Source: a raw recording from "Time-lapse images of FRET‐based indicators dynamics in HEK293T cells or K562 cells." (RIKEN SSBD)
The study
Clustered protocadherins are cell-surface adhesion proteins involved in neuronal self-recognition. FRET indicators for their binding between cells are tested in live human HEK293T cells. Two separately transfected populations were mixed and imaged 24 h later: one expresses mouse protocadherin γB2 with the donor mTurquoise2 in EC1, the other γB2 with the acceptor Venus in EC5. Both lack the intracellular domain and have optimized linkers.

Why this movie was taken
It is one of a set of close-ups of single donor-acceptor contacts, made to compare original with optimized linkers and matched with mismatched pairs; this is a matched pair. Top, cyan: donor (405 nm excitation). Bottom, yellow: acceptor excited directly at 515 nm, not a FRET channel. Both show the same 27.6 x 7.2 µm field, one confocal plane, 60 frames about 1.03 s apart (0 to 60.9 s). Between frames 10 (9.2 s) and 11 (10.3 s), a 515 nm pulse was aimed at an undrawn 2.8 µm circle, about 83% from the left and 27% from the top of each panel, to bleach Venus. Donor brightening there would indicate FRET. Smoothed, enlarged 3x, fixed contrast per channel; no drift or fading correction.

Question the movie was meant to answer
Does donor or acceptor signal at the contact change after the pulse, where, and how does it behave afterwards?

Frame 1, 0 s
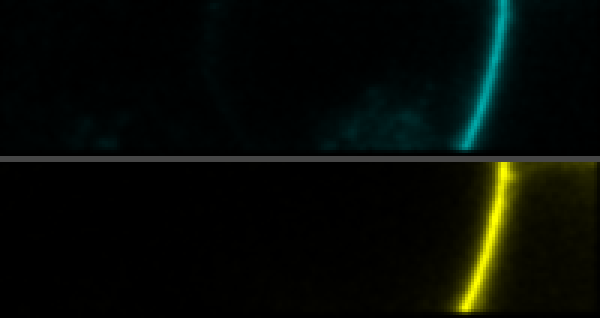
Two HEK293T cells are joined here by a protocadherin γB2 adhesion, with donor molecules on one membrane and acceptor molecules on the other. In structural work on clustered protocadherins, including γB2, matching isoforms bind antiparallel through EC1-EC4, so EC1 of one molecule lies along EC4 of its partner (PMC5106212). That should bring mTurquoise2 in EC1 near Venus in the partner's EC5, close enough for energy transfer. Without the intracellular domain, the extracellular part can still bind, but normal cytoplasmic signalling is lost.

The contact is already mature: both proteins form one continuous, overlapping band, as expected if trans-binding traps molecules that diffuse into it. Faint patchy donor signal lies on one side of the band, probably protein in the secretory pathway, and weak Venus signal on the other, so the donor and acceptor cells can be told apart. A very faint donor arc about 13 µm away curves round a dark, featureless area with the patches nestled against it. It could be the donor cell's nuclear envelope and ER as easily as its free membrane, so it is not a safe reference for how strongly the contact concentrates donor.

Overlap at this resolution does not prove binding. The pulse will destroy Venus on the upper part of the contact: if Venus is quenching mTurquoise2, the donor should brighten there, and later Venus return would report how freely the molecules exchange.

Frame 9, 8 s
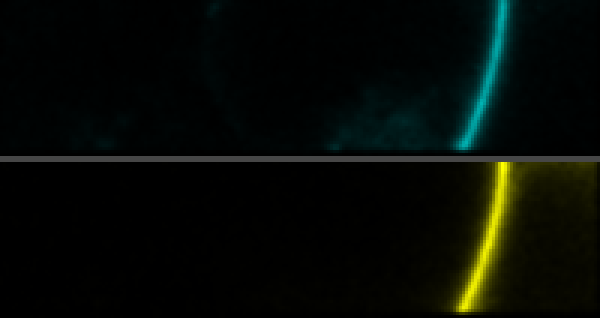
The adhesion holds steady through this pre-pulse baseline. Both membranes keep their position and curvature, and donor and acceptor stay in one continuous band, so over 8 s the bound pool looks stable, although molecules could still be exchanging within it unseen.

The acceptor cell's cytoplasm is less still. A small Venus-bearing spot touching its side of the upper contact at 0 and 1 s is gone by about 3 s. This is probably a transport vesicle or endosome that left the confocal plane; fusion with the membrane would look the same here. The donor cell's internal patches also shift slightly, which would fit moving secretory or endosomal compartments.

Venus dims slightly along the whole contact, most likely because repeated 515 nm imaging bleaches it, rather than because protein is leaving. mTurquoise2 shows no clear matching rise. Any pulse effect must therefore be local and abrupt to stand out from this slow, uniform fading.

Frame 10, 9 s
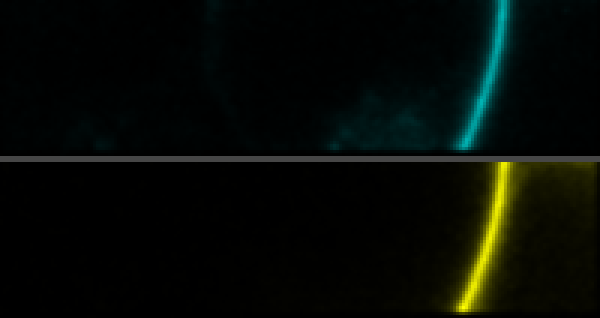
The adhesion does not visibly change in this last second before the pulse. The two membranes stay apposed along the same curve, and neither mTurquoise2 nor Venus shows a local gap or bright spot on the upper contact, where the pulse will land. Small differences in the donor cell's internal patches are no larger than frame-to-frame noise.

This is therefore the reference state: intact Venus lies along the whole contact, and any energy transfer from mTurquoise2 is still in place. A steady donor level cannot show whether that transfer exists, because a quenched donor and a scarcer unquenched one could look equally bright. Only removing the acceptor can separate them, and the unbleached lower contact will serve as an internal control.

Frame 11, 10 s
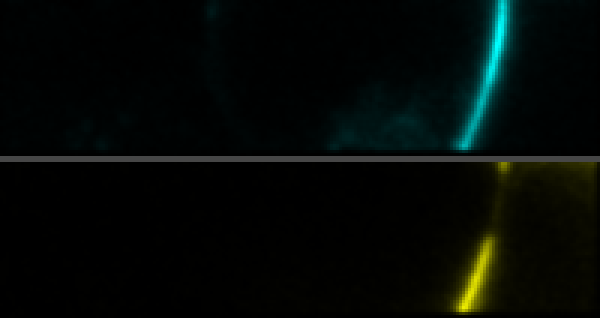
Venus was quenching mTurquoise2 across this contact, and the pulse has relieved that quenching. The acceptor falls to about a tenth along about 3 µm of the upper contact, and mTurquoise2 rises by about 60% at the centre of the same stretch, an apparent transfer efficiency near 37%. On the lower contact, where Venus survives, the donor changes by only 1-2%. Because donor and acceptor were expressed in separate cells, this is good evidence for energy transfer between γB2 molecules on opposing membranes, as expected from antiparallel trans-binding. In other systems, bleached YFP can turn into a donor-like emitter, and light at the YFP wavelength can brighten cyan proteins by 10-15% (PMC3072413). Either could add a little, but in a mismatched contact from this set a similar Venus loss raised the donor by only about 2%.

The adhesion itself looks intact: the donor band stays continuous and in place, so the Venus gap reflects destroyed fluorophores, not proteins leaving or cells separating. The gap's lower edge is still abrupt, and a dimmer Venus remnant persists beyond its far end, so little mixing with unbleached molecules has occurred yet. That fits bound, slowly moving acceptors, but one post-pulse frame cannot measure mobility.

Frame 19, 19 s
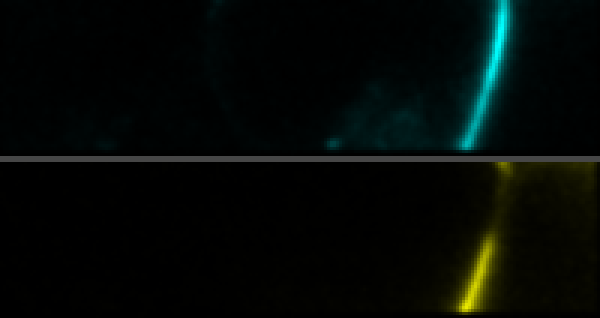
The bound γB2 pool is barely exchanging: nine seconds after the pulse the Venus gap is still open, its lower edge remains where it was cut, and mTurquoise2 stays about 60% above its earlier level along the bleached stretch. A freely diffusing membrane protein would typically have blurred that edge over a micrometre or more by now. On the contact itself Venus stays near a tenth of its starting level, with no clear return after the first second or so. A slight gain lies about half a micrometre to the acceptor cell's side, so it is more likely a mobile pool just inside that cell than bound γB2. The donor stays unquenched because few intact acceptors have replaced the bleached ones.

Without the intracellular domain, cytoplasmic anchoring through γB2's own tail cannot explain this slowness. In HEK293 cells, the related γB4 lacking its intracellular domain forms ordered zigzag arrays at contacts (PMC11830823), and similar assemblies could hold γB2 this way.

Surviving Venus on the lower contact dims slightly, consistent with imaging bleaching. In the donor cell, a compact donor-bearing spot sharpens beside the internal patches at about 13 s and persists, probably a transport vesicle or endosome.

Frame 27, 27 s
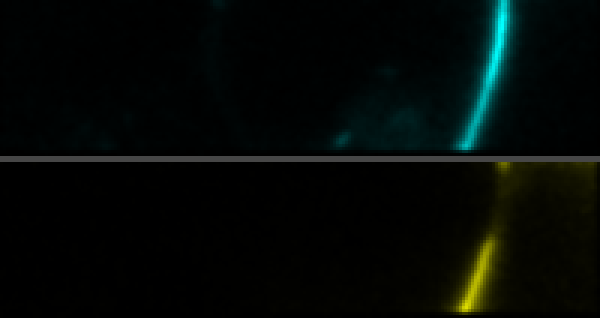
The γB2 adhesion is still almost frozen 17 s after the pulse. The Venus boundary sits where it was cut, with no measurable widening, which puts effective diffusion below about 0.002 µm²/s, far slower than for most free membrane proteins. mTurquoise2 beside the bleached acceptors still stands about 60% above its earlier level, so intact acceptors are not re-pairing with it in number.

The weak Venus gain now sits clearly on the acceptor cell's side of the contact, about half a micrometre in, where it has risen by about half since the pulse and levelled off by about 22 s. On the contact itself Venus has not recovered. This fits a mobile pool in ER or other compartments just inside the acceptor cell, refilling from outside the bleached zone, rather than γB2 returning to the adhesion. The Venus remnant above the gap shrinks and dims slightly, which fits imaging bleaching or slight mixing with bleached neighbours.

In the donor cell, the compact donor-bearing spot creeps about 0.5 µm toward the internal patches and elongates, mostly after 22 s. This is probably a transport carrier or endosome, moving far more slowly than a typical motor-driven run.

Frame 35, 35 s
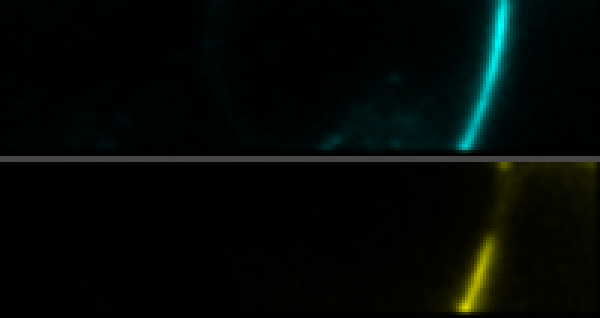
The γB2 adhesion remains locked in place 25 s after the pulse. The Venus boundary is as sharp as when it was cut, which lowers the ceiling on effective diffusion to about 0.001 µm²/s. mTurquoise2 beside the bleached acceptors has slipped only slightly, from about 60% to 56% above its earlier level, so those donors have not regained many intact partners. The weak Venus gain on the acceptor cell's side of the gap stays near its plateau, and the contact itself shows no recovery.

The donor cell's secretory or endosomal traffic is livelier. The elongated donor-bearing carrier reverses its earlier drift, stretching at about 30 s and shifting roughly 0.5 µm away from the contact by 31 s, then nearly stopping. A brief pull by a motor is plausible. A faint spot trails it at 31 s, which could be fission or a separate vesicle. Two small puncta also sharpen among the internal patches, probably vesicles entering focus. None visibly reaches the contact, so vesicle delivery is not visibly remodelling it.

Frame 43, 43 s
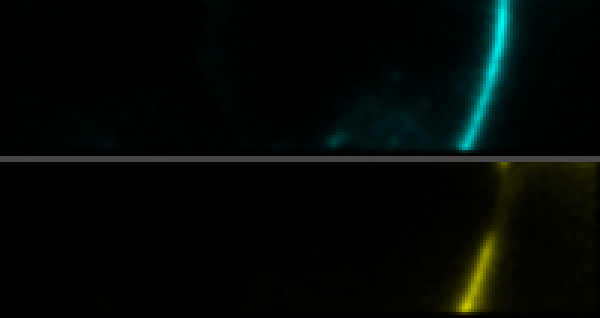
The γB2 adhesion stays almost immobile 33 s after the pulse: the Venus boundary is neither displaced nor measurably softer than when it was cut. Intact and bleached acceptors are therefore not mixing visibly across it. The Venus remnant above the gap keeps fading, which fits imaging bleaching plus some mixing with bleached neighbours.

mTurquoise2 beside the gap is still about 50% above its pre-pulse level but has lost roughly a sixth of its gain since 27 s. Venus on that stretch has not returned, so renewed quenching by intact acceptors is unlikely to be the main cause. Imaging bleaching of the donor is more likely, because donor signal away from the contact fades too; slow movement of donors along the membrane could also contribute.

In the donor cell, the elongated carrier briefly looks double at 36-38 s, rounds up and dims by 40 s, then brightens and lengthens again within about 0.1 µm of where it was at 35 s. Back-and-forth shifts like this suggest a tethered or confined compartment rather than sustained motor transport. The upper punctum fades by 43 s, probably leaving focus.

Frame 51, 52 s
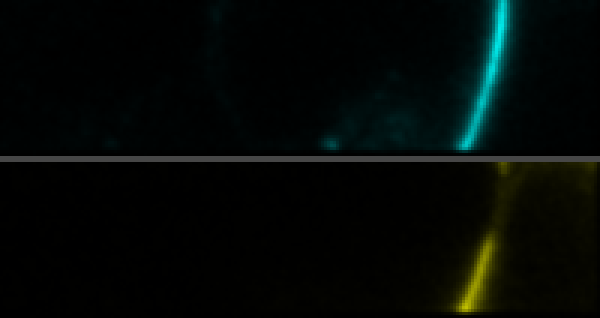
The γB2 adhesion still holds its bound acceptors almost in place 42 s after the pulse. The lower Venus boundary has neither advanced nor blurred. mTurquoise2 also stays about 45-50% above its earlier level along the bleached stretch, dimming slowly while Venus there stays near a tenth, so intact acceptors have not visibly re-paired with those donors in number.

The one change is at the far end of the gap, where from about 48 s the Venus remnant lengthens by roughly 0.2-0.3 µm into the bleached stretch; its outer part brightens only briefly. Intact γB2 may be creeping in from the contact beyond the field, but a Venus-bearing vesicle at the membrane or a slight focus change is equally possible. Without matching movement at the lower edge, this is not evidence of general exchange.

In the donor cell, the carrier shifts about 0.3 µm away from the contact again and becomes more compact, which supports confined back-and-forth motion.

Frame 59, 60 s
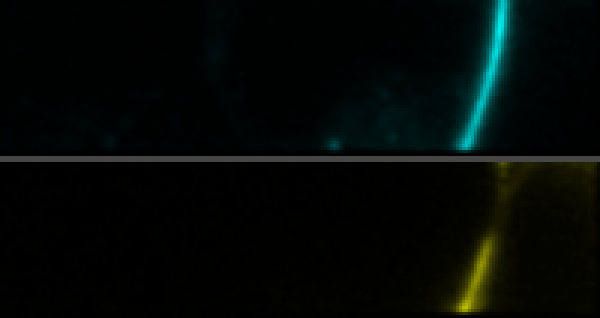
The γB2 adhesion keeps its bound acceptors in place to the end, 50 s after the pulse. The lower Venus boundary stays where it was cut and no wider, so effective diffusion across it is below roughly 0.001 µm²/s. mTurquoise2 remains just over 40% above its pre-pulse level along the bleached stretch. It has lost about 30% of its gain since 27 s with no matching Venus return, which fits donor bleaching better than restored quenching. Stable trans-bound assemblies could hold acceptors this still, though the movie cannot show a lattice directly, and in a mismatched contact from this set the Venus edge stays just as fixed.

The outer Venus remnant dims again, but weak signal just inside the gap stays slightly above its level before 48 s, with faint patches at 59-60 s. That could be a little local inflow, a vesicle or a focus change, and is too small to call recovery.

In the donor cell, a small punctum among the patches, in focus since about 31 s and about 3 µm from the contact, has barely moved and is probably a vesicle held in place. The older carrier shifts about 0.1 µm toward the contact, still confined. Neither reaches the adhesion.

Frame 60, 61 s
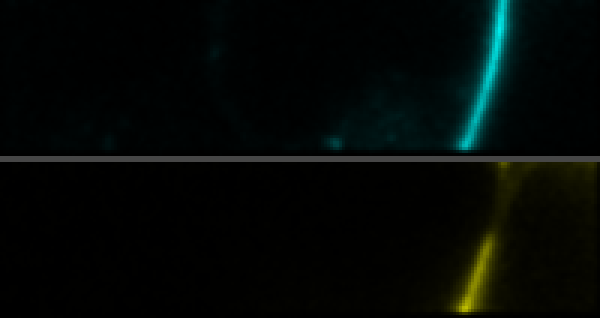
The γB2 adhesion does not visibly change in this last second. The lower Venus boundary stays where it was cut and mTurquoise2 remains bright along the bleached stretch. The faint Venus patches below the far remnant are less distinct than at 59-60 s, though weak signal still lies there, too little to call recovery.

For this matched pair, then, the donor rose abruptly only where Venus was destroyed, kept about 70% of its gain over the remaining 51 s, and Venus on the contact did not return. The simplest reading is energy transfer between γB2 molecules bound across the two membranes, with acceptors that exchange little within a minute. A mismatched contact from this set, with γA3 EC2-EC3 in the acceptor, lost as much Venus yet gained only about 2% donor signal. The rise therefore depends on matching, and conversion of Venus to a donor-like emitter can explain little of it.

In the donor cell, the carrier stays put. A faint speck on the distant arc resembles specks seen at other points along it earlier, too little to interpret.

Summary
Protocadherin γB2 molecules on two HEK293T cells bind across the contact, probably antiparallel as in structural work (PMC5106212), bringing mTurquoise2 close to Venus. From 0 to 9 s both markers form one continuous, steady band, consistent with trans-binding trapping protein at the contact. By 10.3 s the pulse has cut Venus to about a tenth along about 3 µm of the upper contact, and mTurquoise2 rises by about 60% there without the membranes moving. This fits lost acceptors no longer quenching their bound donors. Through 61 s the lower Venus boundary stays where it was cut, Venus on the contact does not return, and the donor keeps about 70% of its gain, so few bleached acceptors are replaced. Stable extracellular assemblies, perhaps like the arrays formed by γB4 without its intracellular domain (PMC11830823), could explain this. Surviving Venus fades gradually with imaging. In the donor cell, a probable vesicle or endosome jiggles back and forth without reaching the contact.

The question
Yes: both signals change at the pulsed contact. Between 9.2 and 10.3 s Venus drops to about a tenth on the upper contact and mTurquoise2 rises about 1.6-fold along the same stretch. Afterwards, Venus there stays near a tenth. The donor holds its gain to about 27 s, then slips to about 1.4-fold by 61 s, probably mainly through donor bleaching. Very few donor pixels clip, so the rise gives an apparent transfer efficiency near 37% for this contact, an average over bound and unbound donors. Energy transfer across the contact is the simplest reading: two other matched γB2 contacts also brightened (about 1.3- and 1.5-fold), while a mismatched contact with a similar Venus loss rose only about 2%. This leaves little room for Venus converting to a donor-like emitter. The original-linker comparison needs other movies.

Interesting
1. γB2 acceptors exchange very slowly without their cytoplasmic tail: the lower boundary is no wider 50 s after the pulse, so effective diffusion is below about 0.001 µm²/s. Matched trans-binding could hold them, but a mismatched contact keeps an equally fixed Venus edge, so cis-assembly, binding between like molecules or crowding must also be considered. Confidence is high for slow exchange, low for the cause. Test by longer FRAP with mutants lacking cis- or trans-binding, and calcium removal.

2. mTurquoise2 on the unpulsed lower contact rises by about 10%, mostly between 19 and 43 s, while Venus there falls to about 60% of its pre-pulse level. Another matched contact does much the same, so imaging bleaching may gradually relieve quenching there too, making that stretch a slowly changing control. Confidence is moderate. Test with donor-only contacts and lower 515 nm exposure.

3. The weak Venus gain in the gap lies about half a micrometre to the acceptor cell's side, rises by about half by 22 s and then levels off, while the contact itself stays flat. It may be an intracellular pool, such as ER, refilling from outside the bleached zone rather than bound γB2 exchanging. Confidence is moderate for the place, low for the structure. Test with membrane and ER markers and surface-only labelling.

